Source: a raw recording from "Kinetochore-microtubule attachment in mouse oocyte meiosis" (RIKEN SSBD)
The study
The authors ask how the stability of kinetochore-microtubule attachments is controlled during meiosis I in mouse oocytes, looking at kinases and phosphatases that act at kinetochores.

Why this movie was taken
It is one of several recordings of oocytes expressing a PP2A phosphatase regulatory subunit (B56, B55 or PR72) fused to three mEGFPs, apparently to compare where these subunits are found. This one is B56, according to the folder and file name. It was not chosen for what it shows. No drug or other treatment is recorded. Left panel: fluorescence, maximum projection of 17 planes 1.5 µm apart; green is the B56 fusion, magenta is H2B-mCherry (chromosomes). Right panel: transmitted light, middle plane only. 66 frames about 15 min apart, 0 to 976 min; the meiotic stage at time 0 is not recorded. Field 30 µm, so only part of the oocyte is seen. Whole-field jumps are probably the microscope re-centring. Images are smoothed, gamma 0.8, with fixed contrast per channel for this movie, so weak signal may be mostly background; bleaching is uncorrected. One frame is missing (black). Depth is lost in the projection.

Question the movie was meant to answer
Where is the B56 fusion in the oocyte relative to the chromosomes, and does this change over time during meiosis?

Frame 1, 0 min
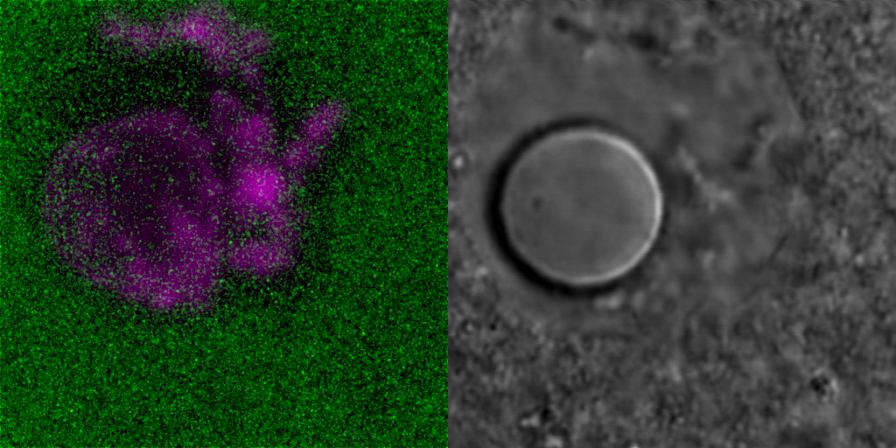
This is a fully grown mouse oocyte, and it still appears to be in prophase I with its nucleus, the germinal vesicle, intact. Smooth nucleoplasm is set off from granular cytoplasm, and a compact nucleolus about 11 µm across remains whole. H2B-mCherry shows chromatin wrapped around much of the nucleolus, with clumps and strands extending into the nucleoplasm. This resembles the "surrounded nucleolus" arrangement of oocytes competent to mature; individual bivalents are not yet resolved.

In such oocytes, high cAMP keeps CDK1 low. Once released, CDK1 drives nuclear envelope breakdown, chromosomes condense, and a spindle assembles without centrioles. Kinetochores then spend hours acquiring stable microtubule attachments before homologues separate. Work in other cells and in oocytes shows that Aurora kinases destabilise attachments by phosphorylating kinetochore proteins, while PP2A-B56, recruited largely through BubR1, counters them. The movie asks whether and when B56 joins the chromosomes.

For now, the B56 fusion shows no accumulation on chromatin. Its weak, grainy signal is spread across the cytoplasm and looks lower over the nucleolus and parts of the nucleus, suggesting that B56 is mainly cytoplasmic, although much of this signal could be background. Kinetochores probably have not yet built the outer layer that would recruit it.

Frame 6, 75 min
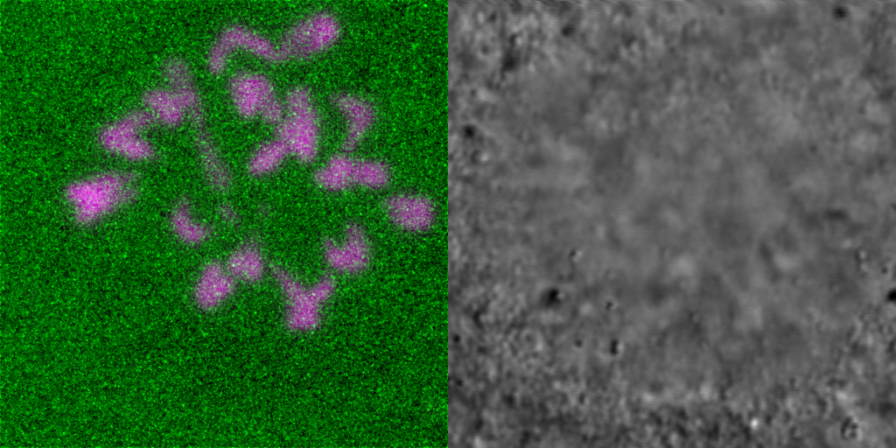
The oocyte has resumed meiosis and is in early prometaphase I. Germinal vesicle breakdown came within the first 15 minutes: the nucleolus disappeared, the sharp nuclear contents gave way to a smooth, organelle-poor zone, and the chromatin drew into a compact mass, presumably under rising CDK1 activity. The B56 fusion filled the former nuclear space by the same time, suggesting that the earlier deficit was real exclusion by the envelope rather than mere background.

H2B-mCherry then shows the mass condensing and loosening from 30 to 45 minutes into individual bivalents or small groups. They spread around a largely chromosome-free centre by 60 minutes and change little by 75. In mouse oocytes, growing microtubules push bivalents outward onto a spindle ball, which probably explains this, although microtubules are unlabelled.

B56 shows no convincing kinetochore foci, and its overall brightness fluctuates without a trend. Any recruitment is still too weak to see above the cytoplasmic pool.

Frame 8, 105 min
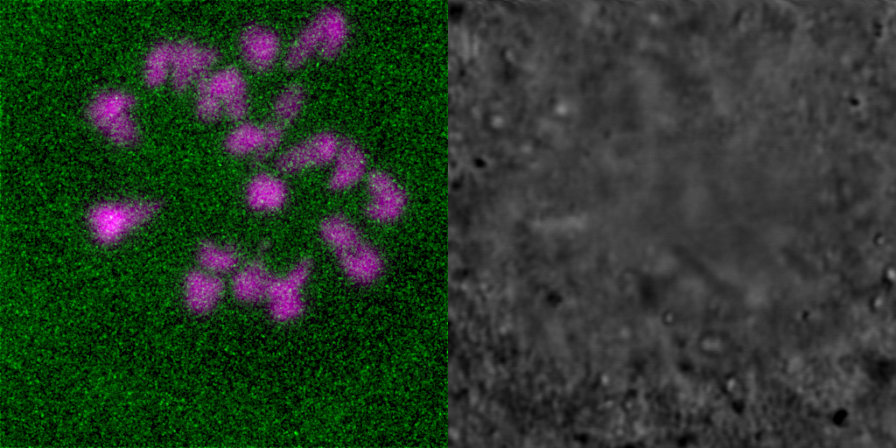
The oocyte remains in prometaphase I, with its bivalents still condensing and shifting but not yet forming a belt or plate. H2B-mCherry shows the long, thin chromatin arm that crossed the group at 75 and 90 minutes no longer distinct at 105, when more bivalents appear as short, compact bodies. Condensin-driven shortening probably contributes, although rotation toward the viewing axis could also shorten them in projection. Neighbouring bivalents regroup over a few micrometres while the loose ring persists, as expected if microtubules push and slide them over a spindle ball before stable end-on attachments form. Bodies projected inside the ring may lie on its near or far surface. One brighter, tapered mass at the edge persists and may be several overlapping bivalents.

B56 still forms no convincing kinetochore foci. Its diffuse signal dims at 105 minutes, but the transmitted light darkens too, so this drop is not good evidence that the oocyte lost B56.

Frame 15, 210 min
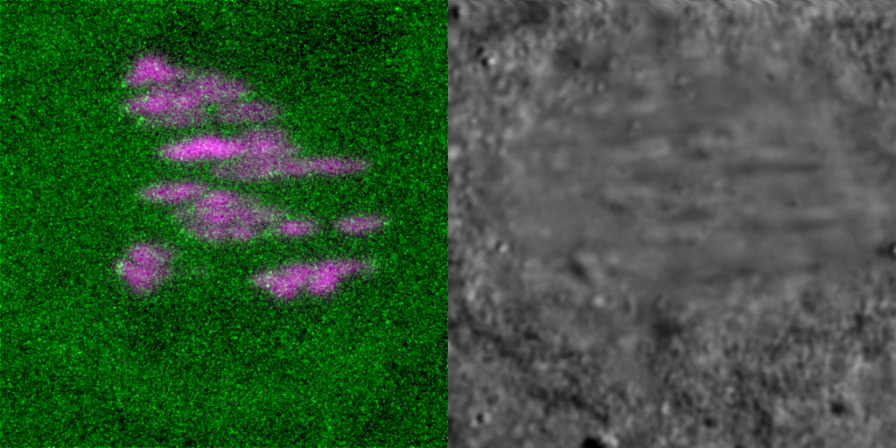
The oocyte has made a bipolar spindle, and its bivalents are now being pulled along the spindle axis. By 135 minutes H2B-mCherry shows the ring breaking up, and by 150 most bivalents form a rough band across the middle, resembling the prometaphase belt. From 180 minutes many are drawn out parallel to one another, along the same direction as the fibrous streaks in the lengthening organelle-poor zone. Those streaks are probably microtubule bundles and stretched chromosomes. Such stretching suggests that sister-kinetochore pairs are being pulled toward opposite poles, but alignment is incomplete: some bodies lie well off the middle, and the band is looser at 210 than at 150. Attachments are probably still being corrected.

B56 now forms faint puncta at bivalent ends, where kinetochores should lie. The first few stand out at 165 minutes, just before most bivalents stretch, and more follow by 210. Their concentration on bivalents rather than in the surrounding cytoplasm argues against noise, though no kinetochore marker confirms their site. Recruitment of PP2A-B56 here could oppose Aurora kinases and begin stabilising attachments. Most B56 remains diffuse.

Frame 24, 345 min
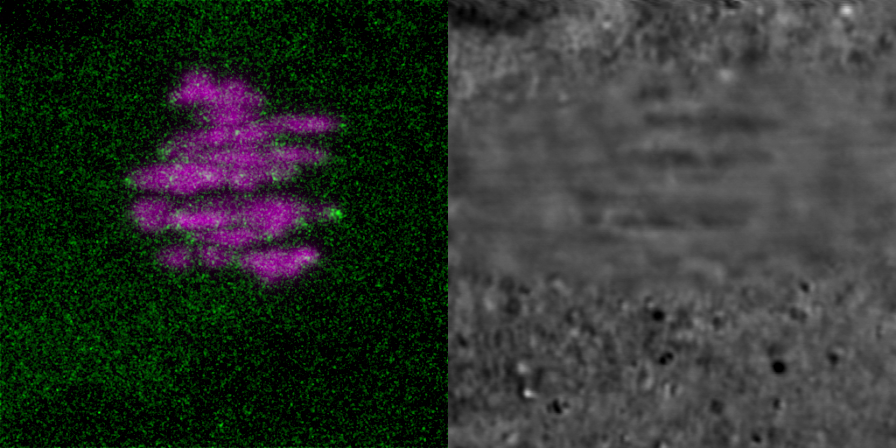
The oocyte is now gathering its bivalents toward the spindle equator, after they first scattered further. H2B-mCherry shows them spread along about 24 µm of the spindle axis at 240 minutes, then drawn into about 14 µm by 300, with little further narrowing. One body lies apart toward one pole from 285 to 315, and no such outlier remains by 330, so it has probably congressed. The bivalents stay stretched along the axis, without a tight plate, suggesting late prometaphase with opposing pulls becoming better balanced. The organelle-poor zone meanwhile narrows and lengthens, consistent with the spindle ball becoming a barrel.

B56 puncta multiply at bivalent ends facing both poles, from about 7 strong foci at 225 minutes to about 20 at 330. This strengthens the case for kinetochore recruitment, and PP2A-B56 there could be helping stabilise attachments as bivalents align. The diffuse signal dims, which improves contrast, but B56 over the bivalents also rises further above the nearby cytoplasm than it did at 225 to 240. Recruitment therefore probably increases, although closer packing of bivalents may add to the signal.

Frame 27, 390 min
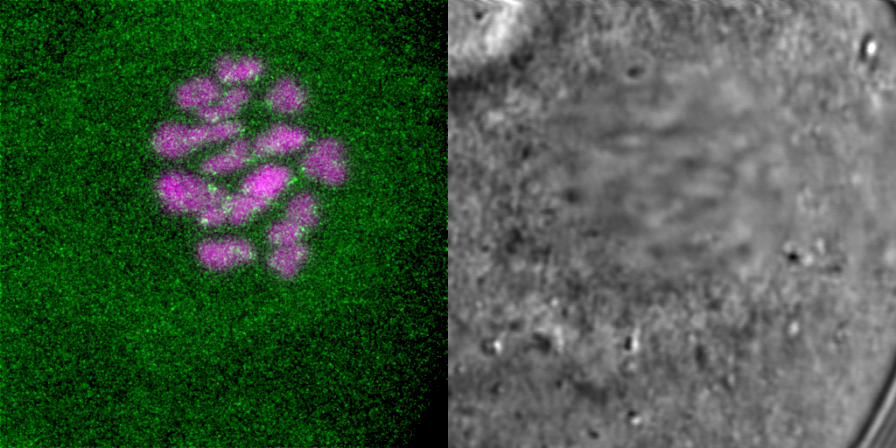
The oocyte holds its bivalents near the spindle equator, then the spindle probably tilts steeply toward the viewer. By 360 minutes H2B-mCherry shows the group drawn in to about 12 µm along the axis, with little change at 375. At 390 the stretched, parallel bivalents are suddenly replaced by separate, plumper bodies spread across a rounded area, while the long fibrous streaks disappear. A tilted, loose plate explains both changes; loss of spindle tension could also shorten bivalents and cannot be excluded. The oocyte edge enters view from 375 minutes, so the spindle may be nearing the cortex, although rolling or re-centring could contribute.

B56 puncta mark several bivalent ends facing both poles at 360 and 375 minutes, supporting kinetochore recruitment. At 390 they remain numerous but lie within the group, on bivalents and between them, rather than along its two polar edges. This is expected if the ends now point along the viewing axis. B56 over the bivalents stands as far above the cytoplasm as at any earlier time. The diffuse B56 signal and the transmitted light both brighten from 375, so illumination, rather than new B56, probably explains that rise.

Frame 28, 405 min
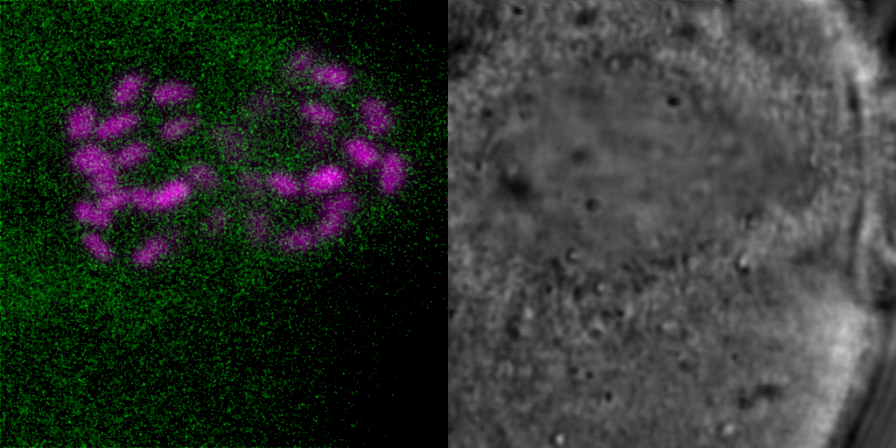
The oocyte has entered anaphase I, and its homologues have separated between 390 and 405 minutes. H2B-mCherry now shows two groups with centres about 13 to 14 µm apart, made of smaller bodies roughly 3 µm long, as expected of sister-chromatid pairs released from bivalents. In other oocyte work, the APC/C triggers this by activating separase, which cleaves cohesin along the arms while shugoshin and PP2A-B56 protect the centromeres. Faint bodies between the groups could be lagging chromosomes, or chromosomes near the edge of the imaged depth.

The organelle-poor spindle zone is elongated with one group near the cortex, which positions it for the polar body, but no extrusion is clear yet. With the spindle lying flat now, the steep tilt I proposed at 390 is less certain, since it would have had to swing back.

B56 puncta are lost, and the chromosomes are now slightly dimmer than the cytoplasm around them. Foci were clear at 360 minutes over an even weaker diffuse signal, so dimming alone does not explain this. B56 has probably left most kinetochores by now. In other mouse-oocyte work most Sgo2, which recruits PP2A-B56 to pericentromeres, is likewise displaced as meiosis I ends [PMC12436617].

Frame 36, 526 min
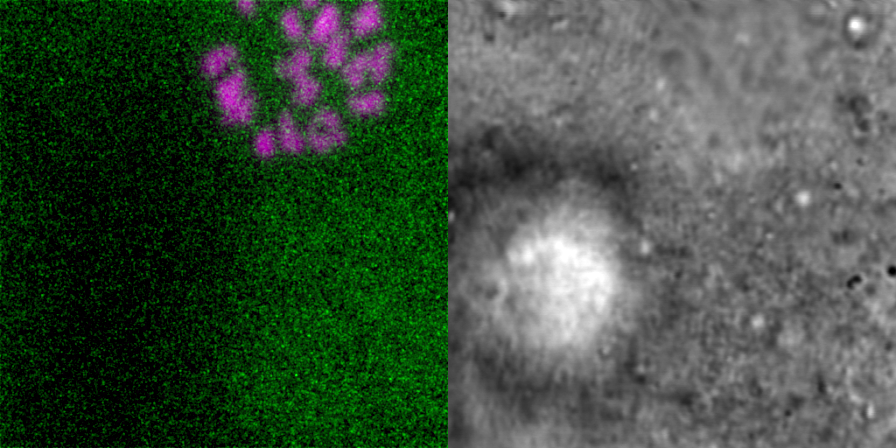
The oocyte has passed through telophase I, and at least one of its chromosome sets has entered meiosis II. By 420 minutes a bulge bounded by a furrow stands at the cortex, and by 465 it resembles a rounded body about 24 µm wide, probably the first polar body. Through 465 a single chromatin mass about 10 µm across is in view. It overlies that body, so it may be the polar-body set.

H2B-mCherry loosens into strands at 480. At 496 the group opens into separate bodies over about 16 µm, and a second group appears, cut off by the field edge. At 511 a few bodies again lie apart from a central cluster, beside fibrous streaks that suggest a new spindle. Both products of the division are therefore probably in view for a time, although which set is which cannot be settled. By 526 separate dyad-like bodies lie in granular ooplasm, so the view has probably moved to the oocyte's own set.

No convincing B56 foci have returned. B56 stays slightly lower over the chromatin mass than beside it from 420 to 465, but by 526 it is slightly higher over the dyads. Its brighter diffuse signal at 511 to 526 comes with brighter transmitted light and a changed view, so it is not good evidence of new B56.

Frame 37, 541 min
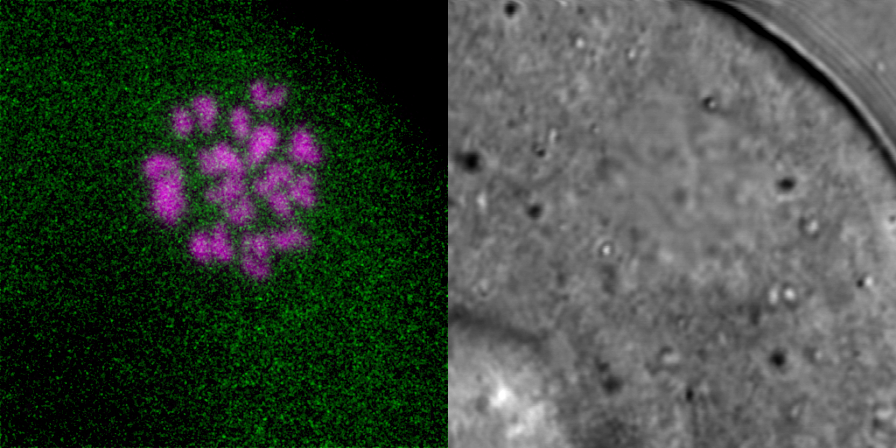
The oocyte stays in early meiosis II, its dyads held in almost the same arrangement over these 15 minutes. The chromosomes and the bright rounded structure beside them shift together, so this is re-centring rather than chromosome movement.

The whole H2B-mCherry group is now in view, about 12 to 13 µm across. Roughly 15 to 20 bodies are distinguishable, many two-lobed, as expected of the 20 dyads whose sister chromatids are still joined at their centromeres. They lie in a smoother zone within granular cytoplasm, several micrometres beneath a cell surface whose broad curve, about 28 µm in radius, fits an oocyte better than a polar body. This supports the view that they are the oocyte's own set. Their round, open spread could be a prometaphase II spindle ball or a loose plate seen end-on, and the projection cannot distinguish these.

B56 still forms no convincing kinetochore foci, but it is about a fifth brighter over the dyads than just beside them, so it may be starting to rejoin them. The bright structure resembles the smooth, refractile sphere that lay beside the spindle before division, so it is probably a droplet or vacuole rather than the polar body.

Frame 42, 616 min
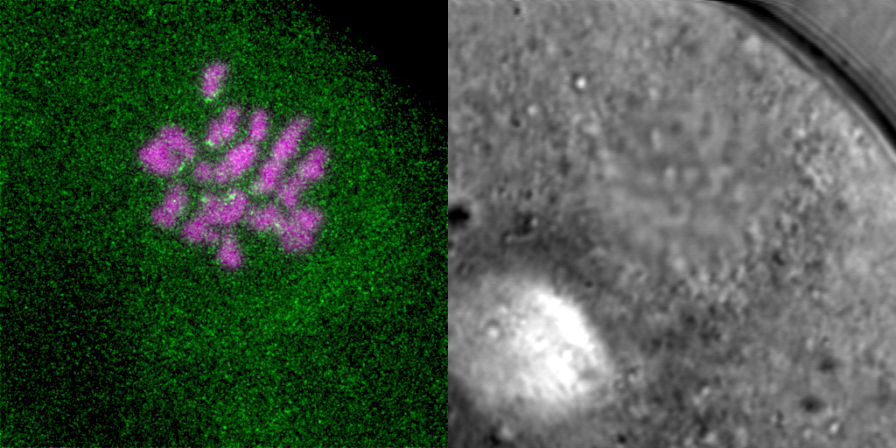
The oocyte is in prometaphase II, and its dyads are becoming ordered without yet forming a tight plate. From 571 minutes H2B-mCherry shows more elongated bodies, and by 616 many lie nearly parallel. Spindle microtubules are probably turning the dyads toward a shared axis, although tilting of the group could also make them look longer. The group still covers about 13 µm, and one dyad sits apart at its edge at 571 and again at 616, so alignment is unfinished.

B56 puncta have returned, faintly at 601 and more clearly at 616, at dyad ends and in gaps between dyads. B56 over the dyads has also risen further above the nearby cytoplasm since 556. In mouse telocentric chromosomes, centromeres lie at the ends, so these are probably kinetochores or centromeres. PP2A-B56 there could stabilise new attachments. In other mouse-oocyte work Sgo2, one of its recruiters, also returns to pericentromeres as oocytes progress into metaphase II [PMC12436617].

The bright structure emerges as a smooth dome only about 8 µm across at its brightest, small for the body that formed at the cortex, and is probably a droplet in the ooplasm.

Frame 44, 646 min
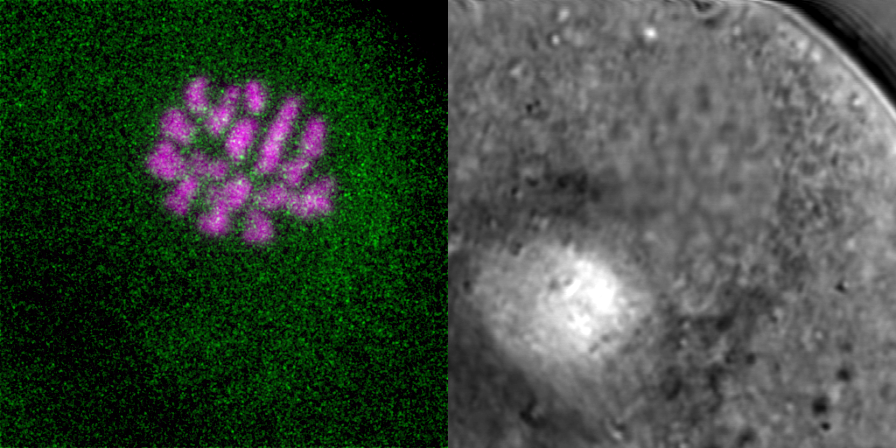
The oocyte is drawing its dyads into a more compact, evenly spaced group, still in prometaphase II or nearing metaphase II. The dyad that sat apart at 616 minutes has no counterpart outside the group at 631 or 646. It has probably been pulled in by microtubules, although a turn of the spindle could also bring it into line in projection. H2B-mCherry shows the group shortening from about 14 to 11 µm along that direction by 631, then changing little.

Several dyads stay long and parallel, but by 646 many others look shorter and plumper, spread over a rounded area. A loose plate tilting toward the viewer would explain this, so the parallel order seen at 616 need not mean steady progress toward alignment.

B56 puncta persist faintly in gaps and at dyad ends at 631 and are weaker at 646. The diffuse signal also dims, so this is not good evidence that kinetochores or centromeres released B56.

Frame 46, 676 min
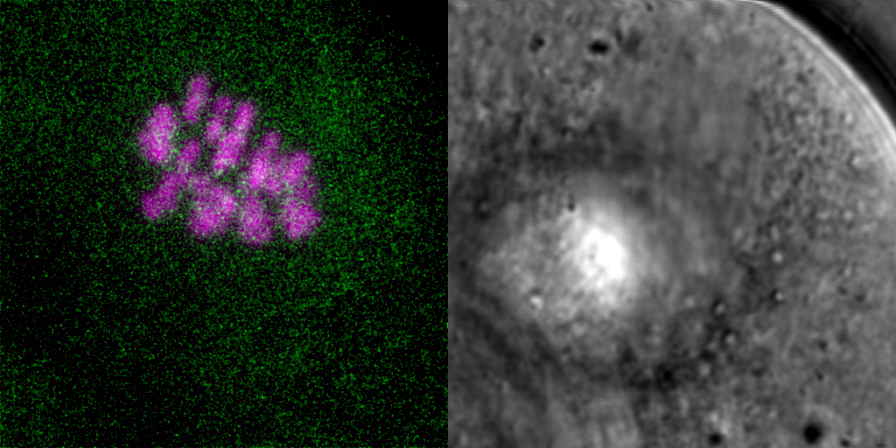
The oocyte is still aligning its dyads in meiosis II, with no sign of sister separation. H2B-mCherry shows more long, parallel dyads at 661 minutes. By 676 the group forms an oblique band about 12 µm long but nearer 9 µm along the dyads' shared axis, with more overlap between neighbours. Balanced microtubule pulls may be gathering them into a loose plate, though a small turn of the spindle would look similar. The return of parallel order weakens my suggestion at 646 that the plate was steadily tilting toward the viewer. In other vertebrate eggs, Emi2 restrains the APC/C and holds metaphase II [PMC11811201], but a settled arrest is not yet shown here.

B56 puncta remain in gaps and at dyad ends while the diffuse signal dims by about a third from 646. B56 over the dyads does not fall with it, so more of the visible B56 now lies at probable kinetochores or centromeres.

The bright dome drifts about 4 to 5 µm relative to the dyads while the cell edge barely moves, as a droplet carried in the ooplasm could.

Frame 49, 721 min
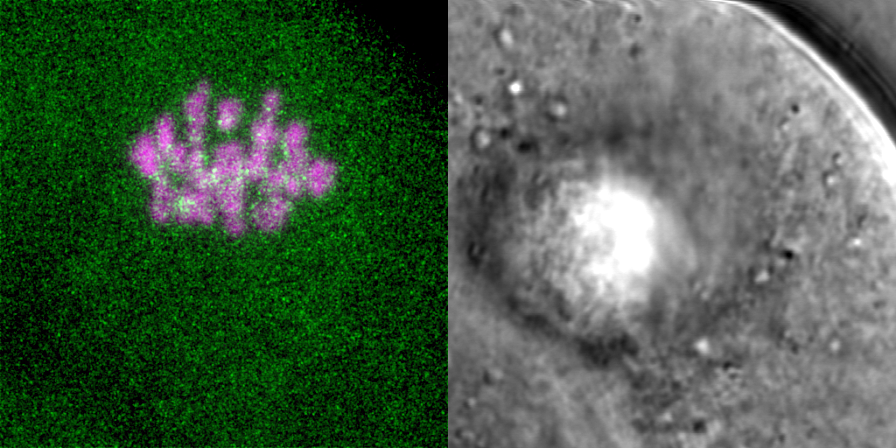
The oocyte still holds its dyads together in meiosis II, in a loose band across the probable spindle rather than a tight plate. H2B-mCherry shows no division into two sister groups. The band stays about 13 µm long, appears most compact at 691 minutes, and by 721 several slender ends project from one side while one rounded body sits among them. Microtubules are probably still adjusting dyad positions, although small turns of the spindle would also change this outline.

B56 puncta become clearer at 706 and by 721 lie mainly within the band, while most projecting ends lack them. In mouse telocentric chromosomes, this fits centromeres held near the equator with arms trailing outward, and strengthens the case for centromere or kinetochore binding, where PP2A-B56 could stabilise attachments. The diffuse B56 signal rises sharply at 721 along with the transmitted light, so that jump is mostly illumination. Bound B56 nevertheless seems to be increasing: at 691 and 706 it stands further above the cytoplasm than at 676, although the diffuse signal has fallen.

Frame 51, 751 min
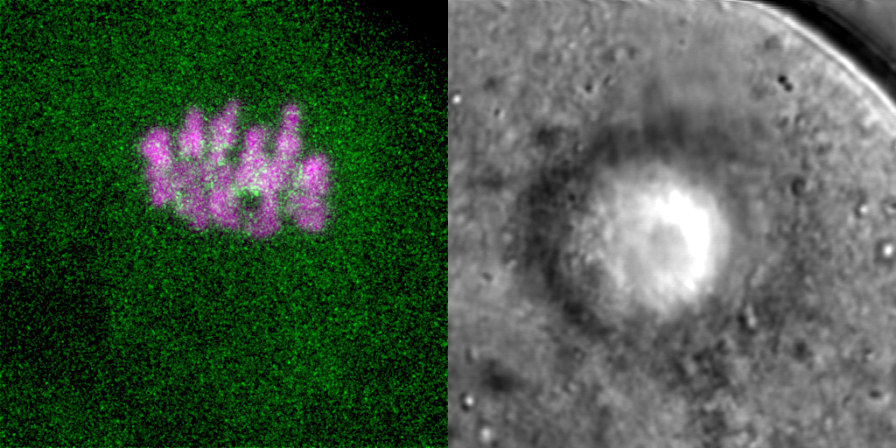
The oocyte keeps its dyads in meiosis II and draws them into a somewhat more ordered plate, with no sister separation. H2B-mCherry shows the band shortening from about 10.5 to 9 µm along the dyads' shared axis, mostly after 736 minutes, while its length settles near 12.5 µm. The rounded body seen at 721 no longer stands apart, and more dyads lie parallel. Microtubule pulls are probably becoming better balanced, although a small turn of the spindle would look similar.

B56 puncta persist inside the band, with a bright cluster between dyads at 736, while most outward-pointing arm ends stay bare. This continues to fit centromeres or kinetochores held near the equator. Compared with 616 minutes, when illumination and diffuse B56 were similar, B56 over the dyads now stands about twice as far above the nearby cytoplasm, so the plate has probably recruited more.

The bright dome drifts about 3 µm relative to the dyads and becomes rounder. It behaves like a droplet moving through the ooplasm into the imaged plane.

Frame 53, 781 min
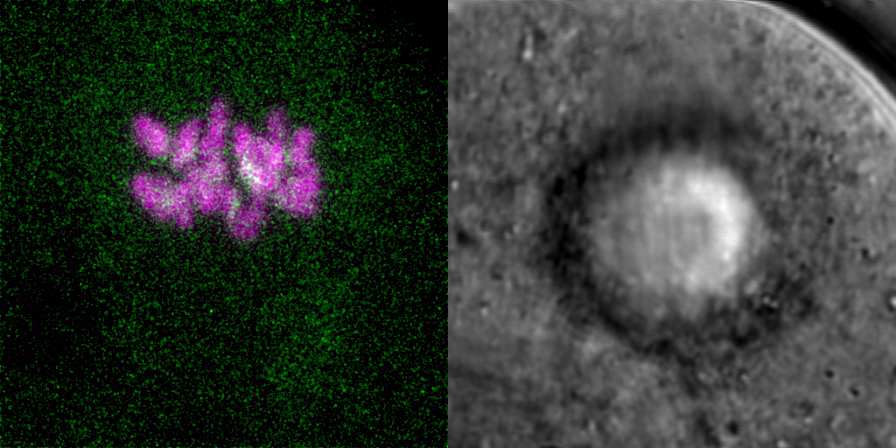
The oocyte still holds its sister chromatids together in meiosis II, but the two arms of some dyads now lie clearly on opposite sides of the equator. At 766 minutes H2B-mCherry resolves two rows of short bodies where longer, continuous dyads stood at 751; at one end the paired bodies have centres about 3 to 4 µm apart. This need not be anaphase II: the rows remain bridged in the middle, the gaps partly close elsewhere by 781, and the group still spans only 9 to 10 µm along the spindle axis. Arm cohesin is normally lost in meiosis I, so sister arms can splay while centromeric cohesin holds. A slight spindle turn could also reveal the gap.

B56 puncta persist between the rows at 766 and on several dyads near the equator at 781, supporting centromere or kinetochore binding. The diffuse signal falls by about half from 751 while B56 over the dyads barely changes, so this binding does not simply follow the diffuse signal. Its role is open: in other mouse oocytes, pericentromeric cohesin is poorly protected during metaphase II arrest even though Sgo2 returns there [PMC12436617].

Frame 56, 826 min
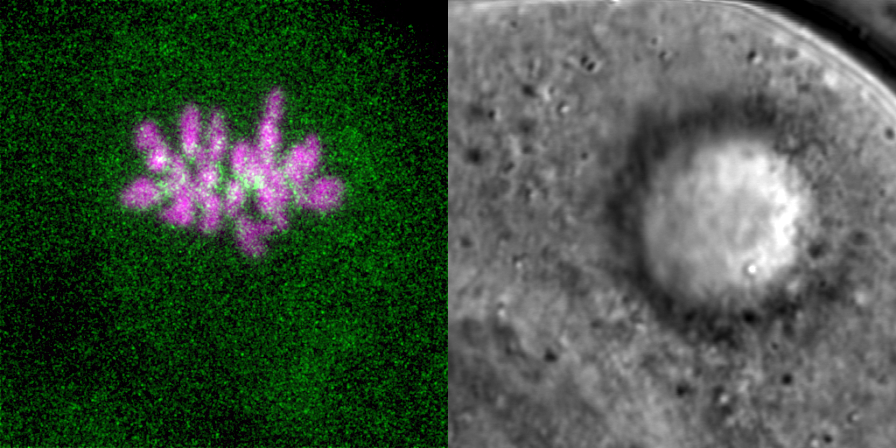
The oocyte still holds its sister chromatids together in meiosis II, and the two rows seen at 766 to 781 minutes have not moved apart. H2B-mCherry shows the gap between them becoming less distinct by 796 and bodies from both sides meeting along a common middle by 826, which strengthens the case for splayed arms rather than anaphase II. The arms now fan outward: the group lengthens along the spindle axis from about 10 to 11.5 µm by 811, then widens to about 15 µm by 826, mainly as end dyads tilt outward. Centromeres are probably held near the equator while microtubules push on free arms, although a spindle turn could contribute.

B56 puncta become clearer at 811 and form a broken line through the middle by 826, leaving most outer arm ends nearly bare. This is the best match yet to aligned centromeres or kinetochores, where PP2A-B56 could stabilise attachments. Illumination and the diffuse signal also rise, but B56 over the plate now stands further above the cytoplasm than at 751 minutes, when both were at least as bright. Recruitment therefore probably continues.

